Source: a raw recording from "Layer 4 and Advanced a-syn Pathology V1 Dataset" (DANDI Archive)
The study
Alpha-synuclein preformed fibrils, which seed Lewy-like aggregates, were injected into mouse primary visual cortex (V1), and neuronal calcium was imaged there in vivo months later. The files do not say whether this mouse received fibrils or was a control.

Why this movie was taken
It is one of many runs collected to follow activity in layer 4 (3-6 months after injection) and at advanced pathology in another mouse line. This is a spontaneous activity run at 4 months in a live Scnn1a-Cre:GCaMP8s mouse, by two-photon imaging of V1. GCaMP8s, mainly in layer 4 excitatory neurons, brightens when they fire; it does not label aggregates. Left: fluorescence, fixed contrast. Right: same field, dF/F above each pixel's 30th percentile in this clip, black 0% to white +118%; decreases are not shown, fine speckle is noise and embossed edges are tissue motion. The excerpt runs 0-59.6 s, 150 frames about 0.4 s apart, each averaging 4 raw frames (10 Hz), so faster events are blurred. Frames were rigidly aligned (largest shift 6 px) and smoothed; bleaching is uncorrected. Scale and orientation are unknown. No stimulus times are given.

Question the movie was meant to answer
What spontaneous calcium activity, if any, do the labelled V1 neurons show, in which cells, when, and how coordinated is it?

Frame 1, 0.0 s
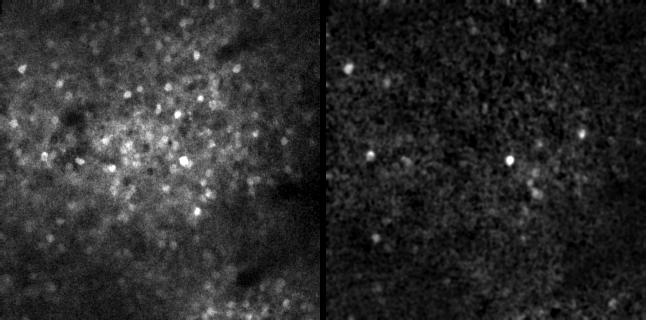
Layer 4 excitatory neurons in mouse V1 receive visual input from the thalamus, amplify it through recurrent connections and pass it on, largely to layer 2/3. Without a timed stimulus, their firing reflects ongoing thalamic and cortical drive, which in other work varies with arousal and locomotion. Spikes open voltage-gated calcium channels, and GCaMP8s in the soma brightens as calcium enters, so each cell's fluorescence reports its recent firing. The study asks whether seeded alpha-synuclein pathology alters this activity, but this mouse's treatment is unknown and aggregates are unlabelled.

The labelled population is dense, with many small round somata set in a diffuse glow that probably comes from neuropil and out-of-focus cells; the dark gaps are probably blood vessels. Steady brightness also depends on indicator expression and focus, so many bright somata need not be firing.

Activity at this moment is sparse. One central neuron is far above its own baseline, and a few widely separated cells are also raised, while a small group beside the central neuron shows weaker elevation. Most somata, including several bright ones, stay near baseline. The network is therefore not in a population-wide burst, but one frame cannot show whether these cells began firing together or are at different stages of calcium decay.

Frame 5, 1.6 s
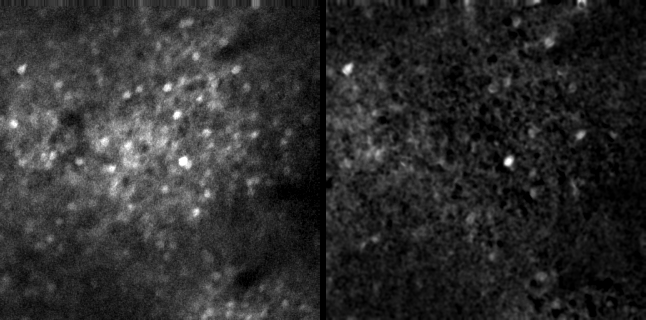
The active layer 4 neurons follow separate time courses rather than rising and falling as one ensemble. The central neuron stays far above baseline throughout. jGCaMP8s signals in mouse V1 halve within a few tenths of a second once a visual stimulus ends [PMC10060165], so this cell probably keeps spiking, although display saturation could hide a partial decay. The upper-left neuron sags by 0.8 s and is strong again by 1.6 s, suggesting renewed firing, while the neuron toward the opposite side strengthens up to 0.8 s and then weakens. The left-hand neuron is already fading by 0.8 s, before the tissue visibly shifts, which fits calcium clearance after its firing slowed.

At 1.2 s the tissue is smeared, probably because the mouse moved. In the same frame diffuse signal rises across the whole field, strongest around the left-hand cells by 1.6 s, and several somata change sharpness or drop out. Movement-linked arousal could recruit neuropil, but locomotion drives V1 excitatory cells much less in darkness than with visual input, in layer 4 as in layer 2/3 [PMC5030095], and the visual conditions here are not stated. A focus or general brightness change explains the rise equally well, since dim and bright tissue gain in similar proportion. It is not yet evidence of coordinated firing.

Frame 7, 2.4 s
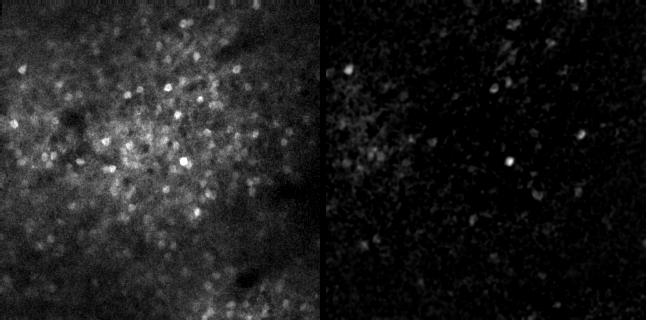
The diffuse signal subsides while a few layer 4 neurons stay active, so their sustained calcium does not depend on that brief field-wide rise. The glow starts to fall by 2.0 s and takes its largest step by 2.4 s, leaving a weak patch around the left-hand cells. Fading neuropil calcium after a short, movement-linked input would fit this speed. But many somata sharpen as the glow drops, so tissue settling back into focus probably contributes, and the two cannot be separated here.

The central neuron remains far above baseline, supporting continued spiking, and the upper-left and right-hand neurons stay raised while slowly declining. A pair of left-hand somata dims with its surroundings, so its signal may include neuropil contamination. A small cell beside the upper vessel rises with the glow, peaks at 2.0 s and has halved by 2.4 s, while one nearer the centre stays modestly raised after the glow has gone; both could be firing weakly or refocusing. Only a handful of somata are raised at the height of the diffuse rise, so no somatic ensemble accompanied it.

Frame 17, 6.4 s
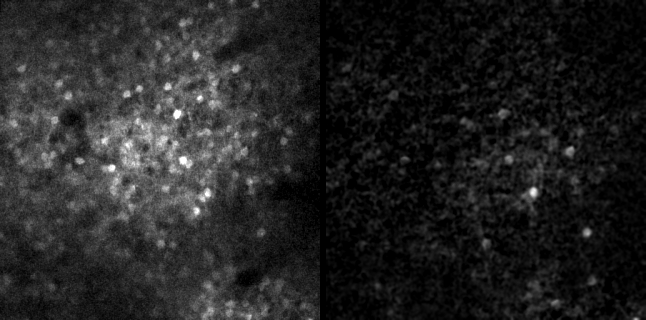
Activity passes from one set of layer 4 neurons to another. The central neuron dims steadily from 2.4 to 5.2 s, to about a third of the ceiling it held before, and starts to recover at 6.0 s. This is slower than GCaMP8s decay after a brief burst, so its firing probably tapers rather than stops abruptly. The upper-left and right-hand neurons also fade, at their own rates, and by 5.2 s only about one soma in a hundred is raised.

A neuron just below and to the right of the central one switches on between 3.6 and 4.4 s, weakens by 5.2 s, and is brightest at 6.4 s, suggesting renewed firing. Fine extensions around it may be its own dendrites filling with calcium, or active neuropil nearby.

At 6.4 s a diffuse rise spreads across much of the field, strongest around this cell. A few scattered somata brighten in the same frame: one in the sparse tissue to its lower right, the bright cell above the centre, and a right-hand neuron slightly below the one active at the start. Shared input probably recruits neuropil and this small subset. The tissue is not smeared as at 1.2 s, but a focus shift may contribute to the glow.

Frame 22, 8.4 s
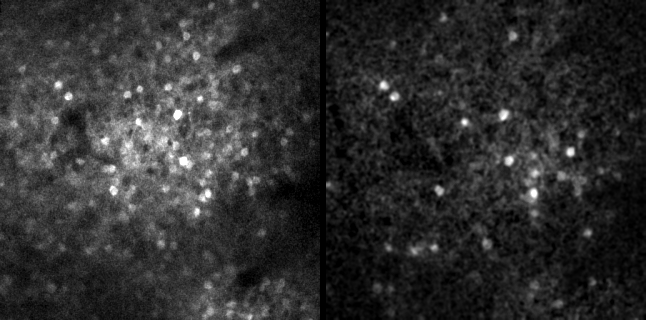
Layer 4 activity shifts from staggered firing in a few neurons to a much broader, partly synchronous recruitment: about one labelled soma in ten is raised by 8.4 s, against one in a hundred at 5.2 s. The neuron below and right of the centre stays far above baseline throughout, so it probably keeps spiking. The cell above the centre strengthens by 6.8 s, while the one in the sparse lower-right tissue peaks around 6.8-7.2 s and then fades.

Between 7.6 and 8.0 s, two adjacent upper-left neurons and another nearer the centre switch on together and stay raised. By 8.4 s the central neuron has strengthened again, as has the right-hand neuron that came on at 6.4 s, which is not the right-hand cell of the opening seconds. A lower-left cell is climbing, and a row of somata below it starts to rise with it. The diffuse signal, weaker at 7.6 s, also returns. Shared thalamic or recurrent input, perhaps with a change in arousal, could drive this scattered subset, each cell responding at its own threshold. Hardly any somata dim in exchange, which argues against a simple shift to another focal plane, and the abrupt, cell-specific rises favour firing. Most somata remain near baseline, so this is not a population-wide burst.

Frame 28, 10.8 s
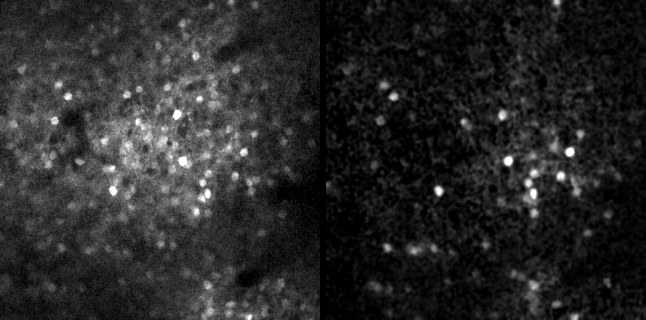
Layer 4 holds its broad recruitment, with the strongest activity in a local group right of and below the centre, while the neurons recruited together at upper left partly separate. That upper-left pair fades in parallel until 9.6 s, but at 10.0 s only the lower cell clearly rebrightens, so a shared onset does not keep the two cells locked. A third neuron below them switches on in the same frame; its ring shape fits cytosolic GCaMP8s excluded from the nucleus. The cell nearer the centre also dims, and an immediate neighbour joins it by 9.6-10.0 s, then weakens.

The central, right-hand and lower-left neurons stay active and strengthen, as does a cell below the right-hand one. A neuron touching the persistently active cell below and right of centre climbs steeply around 9.6-10.4 s. The row of somata at lower left and a cell near the bottom edge climb more slowly over the same seconds, so the recruitment reaches well beyond the local group. Diffuse signal dips only modestly after 8.8 s and stays high, strongest around this group. Sustained shared thalamic or recurrent drive could explain cells rising together at different speeds. Most somata still remain near baseline.

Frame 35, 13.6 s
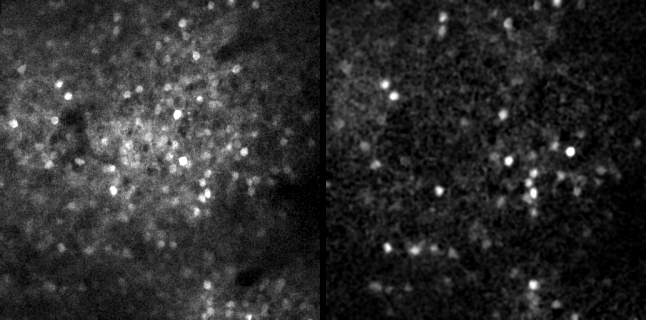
Layer 4 adds the upper-left neurons back to its already active population rather than moving activity from one side to the other. The group right of and below the centre stays strong: by 13.6 s the right-hand, central and persistently active cells are still near the display ceiling, the lower-left neuron holds close to its peak, and the lower-left row and the bottom-edge cell climb further. Only the neuron below the right-hand cell clearly fades, from about 12.4 s. The surrounding glow falls by 12.8 s and then returns, so this somatic calcium is not just neuropil contamination.

The upper-left pair weakens to about 11-12 s, then both cells rebrighten by 12.8 s and keep strengthening to 13.6 s. This second joint rise suggests recurring shared drive, so their separation at 10.0 s was temporary. Diffuse signal appears around them only at 13.2-13.6 s, after the somata rise, and a small pair near the top switches on at the same time. Local thalamic or recurrent input recruiting neuropil could explain this, although uneven focus change is possible. The ring-shaped neuron fades separately, so recruitment remains selective.

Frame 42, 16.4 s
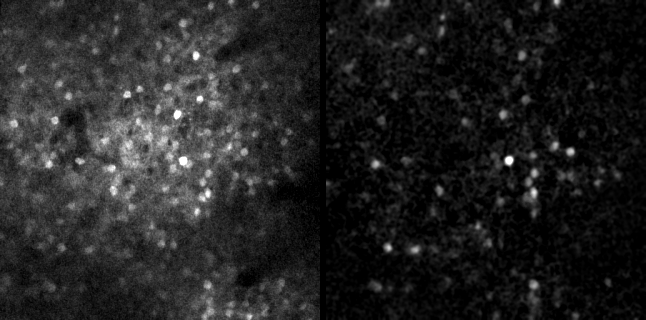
Layer 4 keeps its broad recruitment until about 15 s and then contracts, leaving the central neuron as the strongest signal by 16.4 s. The upper-left pair fades fastest around 13.6-14.4 s and is near baseline by 16.4 s. This shared decline supports a common input being withdrawn, with residual firing probably producing the slow tail. The lower-left neuron also drops by 14.4 s, and the small pair near the top weakens more gradually.

A few cells move the other way. A neuron left of the cell above the centre rises by 14.4 s and fades by 16.4 s, a left-hand cell strengthens through 16.0 s, and one near the top turns on around 14.4-15.2 s and stays modestly raised. Their staggered timing shows that cells leave and join the active population individually.

Diffuse signal returns strongly at 15.2 s, when a fine process beside the central neuron is clearest, possibly an active dendrite. The glow then falls to its lowest level of this interval as the right-hand neuron and the local group dim, probably because shared drive is ebbing.

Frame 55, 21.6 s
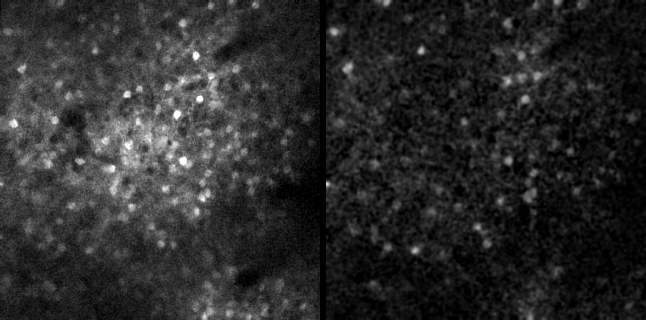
Layer 4 activity turns over again: the central neuron drops out of its dominant role while a few scattered cells fire in its place. It is still far above baseline at 17.2 s, falls by about half between 17.6 and 19.2 s, and partly recovers at 20.0-20.4 s, so its firing probably tapers and then picks up briefly. The right-hand neuron and the group below and right of centre fade over the same seconds, consistent with ebbing shared drive. Their slight return at 20.0-20.8 s comes as diffuse signal rises across the field, so some of it may be shared background.

New activity is staggered. A cell at the far upper left is on by 18.0 s and stays raised; one low in the field rises by 18.4 s; one left of the cell above the centre jumps at 18.8 s and peaks at 19.2-20.0 s; another at upper left switches on abruptly by 20.0 s, peaks at 20.4 s and is partly decayed by 21.6 s. About a tenth of the somata are still raised, most of them modestly.

By 21.6 s a diffuse rise spreads widely, and a row of small spots beside the upper vessel brightens together within a local glow. Local input recruiting neighbouring somata or dendrites is plausible, but focus change cannot be excluded.

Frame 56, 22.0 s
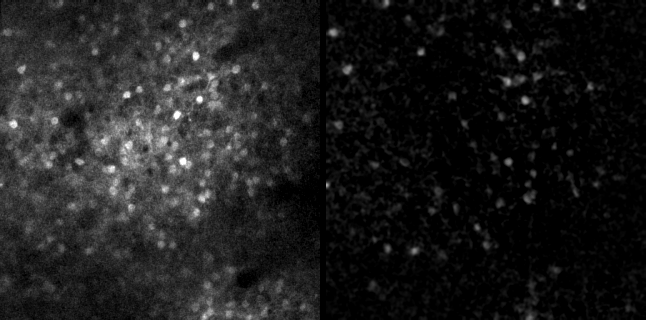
Layer 4 loses its field-wide diffuse signal within 0.4 s, while several somata stay modestly raised. A cell above and right of the centre changes little, and the central neuron and a far upper-left cell dim but stay clearly above their surroundings, so their calcium does not simply follow the glow. Falling neuropil activity could contribute, since GCaMP8s can decay this fast after a brief input. However, dim and bright tissue lose a similar fraction of their light across the whole field, and several weak signals turn into crescents or distorted outlines as their somata shift by less than a cell width. Tissue movement with a focus or common brightness change therefore probably explains much of the drop.

Beside the upper vessel, the row of spots no longer behaves as a unit. The leftmost stays raised, now with a short process-like extension, while its two neighbours dim and a soma just above becomes slightly clearer. The extension may be a dendrite, but displacement could also produce it. This weakens the case for lasting local co-activation at 21.6 s. No new ensemble is convincingly recruited.

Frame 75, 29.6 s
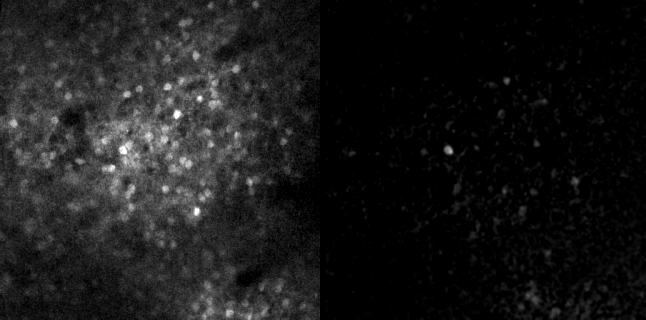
Layer 4's long broad recruitment ends, and a small, scattered subset then fires before the network quietens, with no field-wide burst. At 22.4-22.8 s the field is displaced and dims further, and when it settles by 23.2 s far fewer somata are raised than at 21.6 s. The central neuron is near baseline by 24.0 s and the cell above and right of the centre stays weak. The leftmost spot beside the upper vessel brightens sharply between 24.4 and 25.6 s as a compact soma, which supports a firing neuron there. Around 25.2 s it, a cell right of the field's centre and one near the lower right corner step up together, while cells left of the centre and at the lower edge are already climbing. Shared input could trigger this cluster of onsets, but their decays differ: the left cell sags by 26.8 s and recovers briefly, whereas the vessel-side neuron stays strong to 28.4 s, so firing probably outlasts the trigger in some cells. Another left-central neuron climbs by itself from about 28 s and is strong by 29.6 s.

The faint diffuse signal moves from the upper left to the lower right by 28.4 s. Slow tilt or focus drift is likelier than a travelling wave, because no somatic recruitment follows it.

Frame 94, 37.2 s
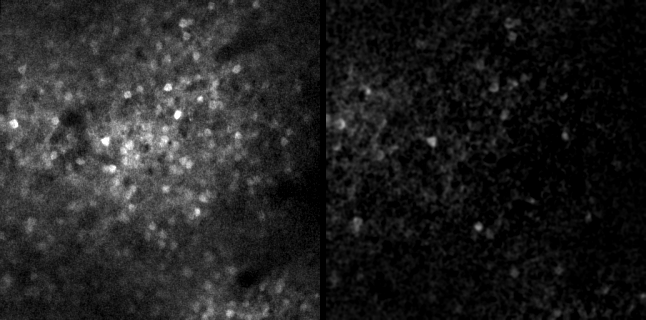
Layer 4 goes through two recruitments separated by a near-silent moment, each involving a different scattered subset. The left-central neuron active at 29.6 s fades over several seconds, with a weak tail to 36.0 s, slower than GCaMP8s decay after one brief burst, so its firing probably tapers. Meanwhile a right-hand neuron climbs from 30.0 s to a peak at 33.6-34.4 s, a cell near the top joins by 32.0 s, and a few neighbours around the field's centre are raised together at 33.6-34.8 s. Shared local input could recruit them, though their staggered onsets argue against a single trigger. One more cell above and right of the centre flashes at 35.2 s and fades within about a second, as expected of a brief burst.

By 36.0 s most of these signals and the diffuse glow have fallen. At 37.2 s a quiet left-central soma, an upper-left cell, the left-edge cell and one toward the bottom all turn on within 0.4 s, inside a rise in diffuse signal that is strongest at left. This is one of the most abrupt joint onsets so far and makes shared drive likely. The tissue does not shift sideways in that step, and each soma rises far more than its surroundings, but tilt or focus change may still explain part of the glow.

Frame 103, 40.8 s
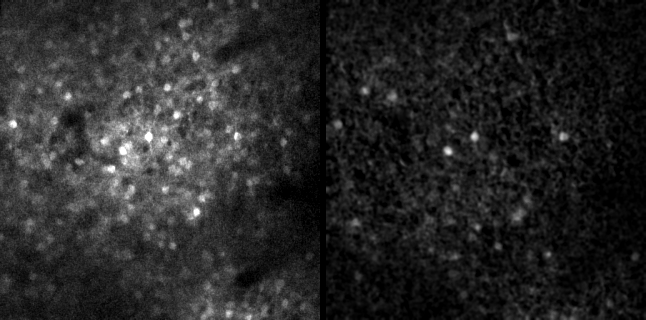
Layer 4 recruits a scattered subset in overlapping steps, first at upper left and then near the centre, with no population-wide burst. The left-sided glow persists to 38.8 s, and by 38.0-38.4 s two neighbouring upper-left neurons are both strongly raised; the left one was already on at 37.2 s and the right one follows by 38.0 s. The right one is the lower member of the pair that rose together at 8.0 and 12.8 s, but its former partner stays silent, so neighbours here fire in changing combinations. This strengthens the case for local excitatory drive, although a brief tissue displacement at 38.8 s means that focus change may contribute to the glow.

The left-central soma peaks at 38.8-39.2 s and is near baseline by 40.8 s; the left-edge cell also peaks then. At 39.2 s activity starts to hand over: a soma low in the field steps on, a neuron nearer the centre begins to rise and is strong by 39.6 s with a fine extension, possibly a dendrite, and a neuron beside the left-central soma climbs again. The last two stay strong as the upper-left cells fade, so recurrent relay or separately timed inputs could explain the handover.

At 39.6 s the diffuse signal is minimal yet many somata remain bright, so their calcium is not merely neuropil contamination. By 40.8 s a right-hand neuron strengthens as diffuse signal returns.

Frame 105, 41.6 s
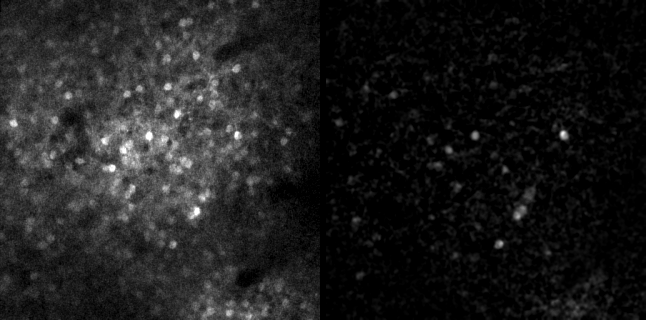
Layer 4 activity moves from the left and centre of the field to a few neurons on the right and lower side, while diffuse signal falls. The right-hand neuron climbs further by 41.2 s and stays strong at 41.6 s. A soma low in the field, weak at 40.8 s, rises stepwise over the same interval. Because these cells brighten as their background darkens, firing is likelier than neuropil contamination or a general brightness change.

A small cluster between them also strengthens, forming an elongated signal that probably combines touching somata, perhaps with a dendrite; slight displacement could sharpen it. Locally shared input could recruit this subset, but the right-hand cell was already active first.

The two neurons near the centre decline on different schedules: the left one drops mostly by 41.2 s, the other mainly afterwards. This fits calcium clearance as their firing slows separately. The upper-left pair is nearly back to baseline.

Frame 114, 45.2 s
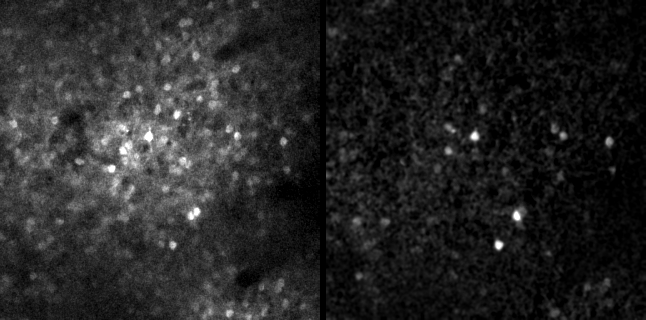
Layer 4 turns from fading, scattered activity to renewed firing in a few separate neurons. The right-hand neuron drops by 42.4 s and is weak at 43.2 s, then partly recovers from 44.0 s, with a neighbour joining by 44.8 s. The low soma also weakens until 44.0 s, then brightens sharply by 44.8 s, consistent with a fresh burst. The cluster above it resolves into touching somata: the left one climbs from 44.0 s and dominates by 45.2 s, supporting cell-specific firing rather than one extended dendrite.

The neuron nearer the centre never returned to baseline and surges at 45.2 s, while a far-right cell strengthens through 44.8-45.2 s. Shared thalamic or recurrent drive could explain these near-coincident rises, though their onsets are staggered.

Diffuse signal rises briefly at 42.4 s, is minimal at 43.2-44.0 s, and returns clearly only at 45.2 s. Several somatic rises precede that return, so neuropil contamination cannot explain them. Most labelled cells remain near baseline.

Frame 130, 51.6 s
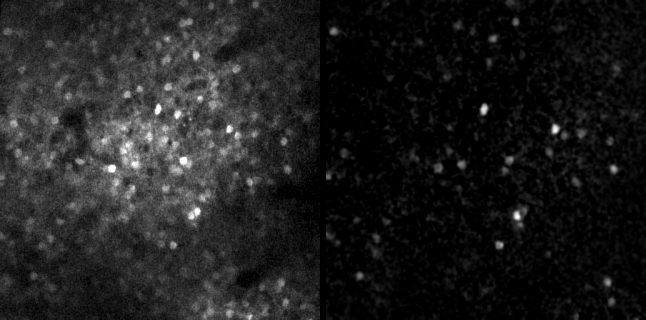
Layer 4 replaces the neurons that surged at 45.2 s with a new scattered set, each cell largely on its own schedule. The neuron nearer the centre dims stepwise and is barely raised by 49.6 s, too slow for decay after one brief burst, so its firing probably tapers. The far-right cell fades by 47.2 s while the neuron below it rises, and the low soma weakens after 47.2 s. The left soma of the touching pair stays strong throughout, implying sustained spiking.

A far upper-left cell is on by 46.4 s, one near the top peaks around 49.2 s, and two left-central somata emerge by 49.6 s. The central neuron of the opening seconds, silent from about 27 to 45 s, climbs slowly again from 48 s and is moderately raised by 51.6 s.

A neuron above the centre, beside but distinct from the bright cell active at 8-16 s, rises from 46.8 s. It and the left member of the right-hand pair are strong at 48.4 s, weaker at 49.6 s and strong again by 50.4 s. Shared drive could link them across that distance. The diffuse signal dips too, but the left soma of the touching pair does not, so a focus shift is unlikely to explain the whole dip. Both remain strong when the glow is minimal at 51.6 s, which favours genuine firing then.

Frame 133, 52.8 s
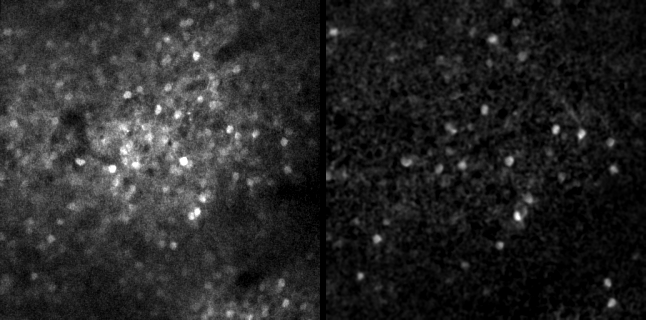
Layer 4 hands activity on again, as the strongest neurons quieten while others climb, mostly one by one. The neuron above the centre holds through 52.0 s, then dims in steps to 52.8 s, consistent with calcium clearing as its firing slows. The left member of the right-hand pair weakens slightly and its touching partner stays weak, while a neuron farther right, in the place of the right-hand cell of the opening seconds, doubles its signal to become one of the strongest. A thin line leading to it at 52.8 s is probably its dendrite. The low soma fades slightly, but the left soma of the touching pair stays raised and a cell just above it joins by 52.4 s.

The central neuron keeps climbing, as does a lower-left one; a cell below the upper vessel is on from 52.0 s, and two small left-central spots emerge at 52.4 s. A left-hand soma switches on only at 52.8 s; its crescent shape could reflect nuclear exclusion of GCaMP8s or slight displacement.

Weak diffuse signal returns widely at 52.0 s and persists. Shared drive may be recruiting neuropil and some cells, but their staggered onsets and opposing changes argue against a common burst or simple brightness change.

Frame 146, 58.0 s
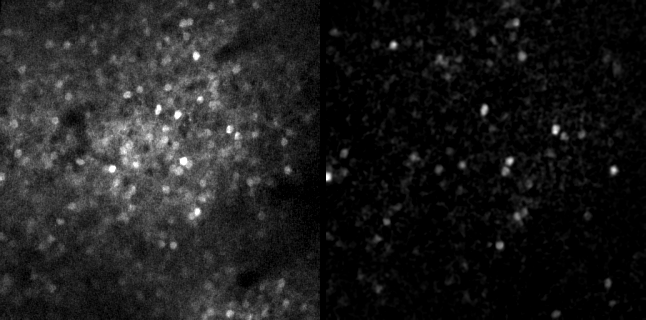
Layer 4 concentrates its strongest activity in a few separated neurons, then keeps several of them active as the diffuse signal falls away. The neuron above the centre, only moderately raised at 53.6 s, surges by 54.4 s, stays high through 56.4 s and, after a brief dip and recovery, declines by 58.0 s. A renewed burst followed by sustained firing probably explains this. The central neuron that dominated the opening seconds is again one of the brightest cells: it climbs over several seconds, peaks around 56.4-56.8 s and is still strong at 58.0 s, so the same cell returns after a long silence. A left-edge cell climbs from 55.2 s and remains strong. An upper-left neuron turns on by 55.2 s and peaks at 56.8-57.2 s. Meanwhile the lower-left cell and the left soma of the touching pair fade, and the left-hand crescent is largely gone by 54.4 s, so its activation was brief or partly displacement.

Diffuse signal rises at 54.4 s, strongest at upper left, and drops steeply by 58.0 s. The left member of the right-hand pair nevertheless rebrightens then, and its touching neighbour is raised too, favouring renewed local firing over neuropil contamination. The staggered peaks suggest loosely shared drive at most.

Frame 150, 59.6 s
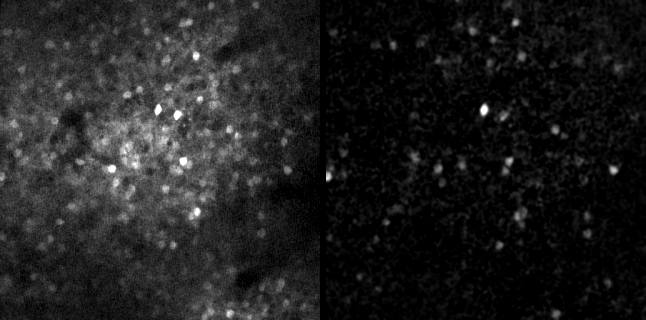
Layer 4 ends the clip as it has behaved for much of it, with one neuron renewing its firing while others quieten independently. The neuron above the centre keeps dimming until 58.4-58.8 s, then climbs in two steps back to the display ceiling at 59.6 s, probably a fresh burst on top of residual calcium. The bright soma beside it rises slowly from near baseline and is still only modestly raised by 59.6 s. Local shared drive could link them, but a faint outline around that soma at 58.8 s suggests slight displacement contributes.

The left member of the right-hand pair and the upper-left neuron fade as the interval begins, while the left-edge, far-right and central cells stay active. Opposing changes argue against a common brightness change. Diffuse signal is lowest at 58.4-58.8 s and returns weakly from 59.2 s.

Across this minute, activity involves a minority of cells. One prolonged recruitment from about 8 to 21 s raises roughly a tenth of the somata together, and smaller, mostly staggered subsets fire before and after it; there is no population-wide burst. Without treatment status or a comparison animal, none of this can be tied to alpha-synuclein pathology.

